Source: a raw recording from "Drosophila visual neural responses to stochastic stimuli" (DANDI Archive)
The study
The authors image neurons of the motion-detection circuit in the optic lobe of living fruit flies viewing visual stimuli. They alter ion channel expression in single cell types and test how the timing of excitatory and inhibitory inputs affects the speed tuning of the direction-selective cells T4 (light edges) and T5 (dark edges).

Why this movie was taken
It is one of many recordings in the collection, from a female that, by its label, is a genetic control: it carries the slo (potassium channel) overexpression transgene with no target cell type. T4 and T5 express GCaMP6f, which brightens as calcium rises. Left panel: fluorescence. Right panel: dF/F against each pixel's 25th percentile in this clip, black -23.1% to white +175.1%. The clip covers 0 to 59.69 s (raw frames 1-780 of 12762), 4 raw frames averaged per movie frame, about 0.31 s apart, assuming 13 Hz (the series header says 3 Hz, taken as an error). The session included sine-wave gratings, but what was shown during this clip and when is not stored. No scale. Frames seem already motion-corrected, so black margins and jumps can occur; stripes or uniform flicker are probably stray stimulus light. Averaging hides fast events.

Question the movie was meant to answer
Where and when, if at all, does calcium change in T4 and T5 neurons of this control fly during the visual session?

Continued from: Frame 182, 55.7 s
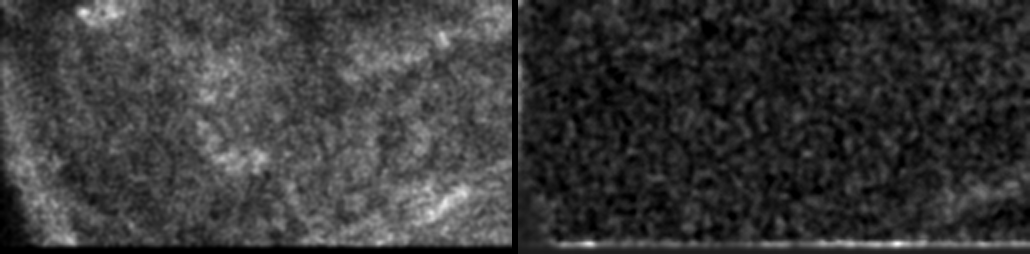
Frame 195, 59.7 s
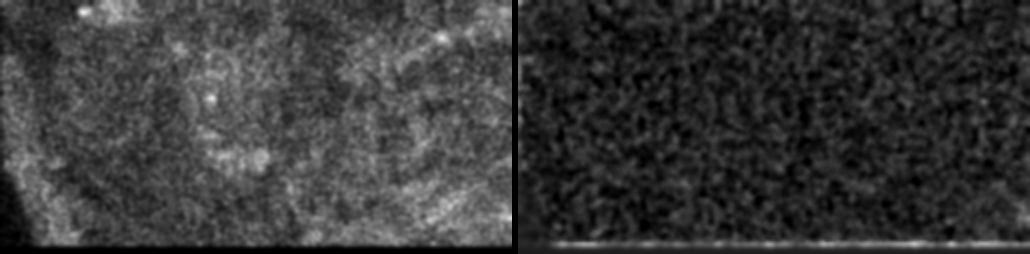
Two small groups of T4/T5 neurites load calcium once more, separately and briefly, before the tissue settles to rest. At 56.3 s part of the top cluster saturates in dF/F and brightens in raw fluorescence, with a faint, curved trail running from it into the neuropil. All of this is gone by 56.9 s. A short depolarisation filling a swelling and its thin branches would look like this, although a momentary focal shift could also flash this strongly labelled cluster.

In the lower corner, fibres near the field margin show only a hint at 57.8 s, sharpen into moderate streaks at 58.5 s and are fading toward baseline by 59.1 s. They follow the path of the fibres active near 34 s, not of the deeper strand that peaked near 54 s. Their return comes about 24.5 s after that earlier rise, at a time when other control recordings are active too, so a repeated stimulus probably drives them. The signal is weak, and the sharper streaks leave movement possible.

Over this clip, calcium probably rises in sparse, local episodes in a few neurites, against largely quiet tissue. The marginal fibres are the best candidates for a visual response; for the other sites, without stored stimulus timing, visual and spontaneous activity cannot be separated.

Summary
T4 and T5 compare excitation and inhibition arriving with different delays from neighbouring points in space. In other work, preferred-direction motion raises their calcium. Here most labelled tissue stays near resting calcium, while a few neurites show sparse, local rises.

In the first second, a patch among streaked fibres fades as processes near the curved tissue edge rise, with a weak, broad rise in the central neuropil. A cluster near the top edge then holds a plateau from 1.2 to about 3 s and clears by about 4.9 s. The edge group brightens briefly at 11.4 s. From 13.5 to 17.5 s its beaded process is active with a long thin neurite, and much of this set returns at 37.2 s. In the lower corner, fibres near the field margin rise at about 8.3–13.5, 32.6–35 and 58–59 s, while a deeper strand rises at 28–29.5 and 52–56 s. Long rests fall between, and at 59.7 s nearly all tissue is at baseline. Decay over about a second fits calcium entry ending while pumps clear the cytosol. Background structure stays steady, so large focal shifts are unlikely, though small ones may contribute.

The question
The movie answers this partly. Calcium probably rises in processes near the curved edge, in part of the top cluster and in two sets of lower-corner fibres. The frames at 0.0, 16.0 and 37.2 s show local signals in both dF/F and raw fluorescence, 9.8 s shows the marginal fibres and 53.5 s the deeper strand. The frame at 59.7 s shows the resting state; its bright lower margin is a motion artefact. The slow brightening of the whole field at about 12–22 and 37–46 s also appears in the cell-free corner by a similar absolute amount, so it is probably stray stimulus light and not calcium.

Several other control recordings show bands of neuropil active together near 8–13, 24, 33–35, 46–47 and 57–60 s. Nothing here resembles that broad drive, but the marginal fibres rise within three of those windows, which suggests a visual response in them. The largest episodes, near 2, 15 and 54 s, mostly miss these windows, so visual and spontaneous activity cannot be separated there without stored stimulus timing. The shared GCaMP6f label cannot separate T4 from T5, and this clip says nothing about speed tuning or the slo manipulation.

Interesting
1. Patterns recur at about 12–14 and 22–26 s, close to the 12 and 24 s repeats in other controls. The marginal fibres rise three times about 24 s apart and the deeper strand twice. A repeating stimulus could drive both at different moments. Confidence is moderate for the timing and low to moderate for the cause, with so few repeats. Aligning the full session to the stimulus log would test this.

2. The beaded process and thin neurite brighten together at 13.5 and 37.2 s, with faint trails between them at 15.1, 15.7 and 38.5 s. The neurite's time course follows the lowest swelling more closely than the upper bouton. They could be one axon with boutons, or cells sharing input. Confidence is low to moderate, since a repeated focal shift could reveal the same set. Sparse labelling with volumetric imaging and a calcium-insensitive red marker would test this.

3. Some signals lose half or more of their dF/F within about 0.3 s, whereas others last about three seconds. This could reflect brief versus sustained calcium entry. Confidence is low, because movement and dF/F saturation obscure the time courses. Faster imaging of the same neurites with voltage and calcium indicators, while monitoring focus, would distinguish sustained depolarisation from slow clearance.

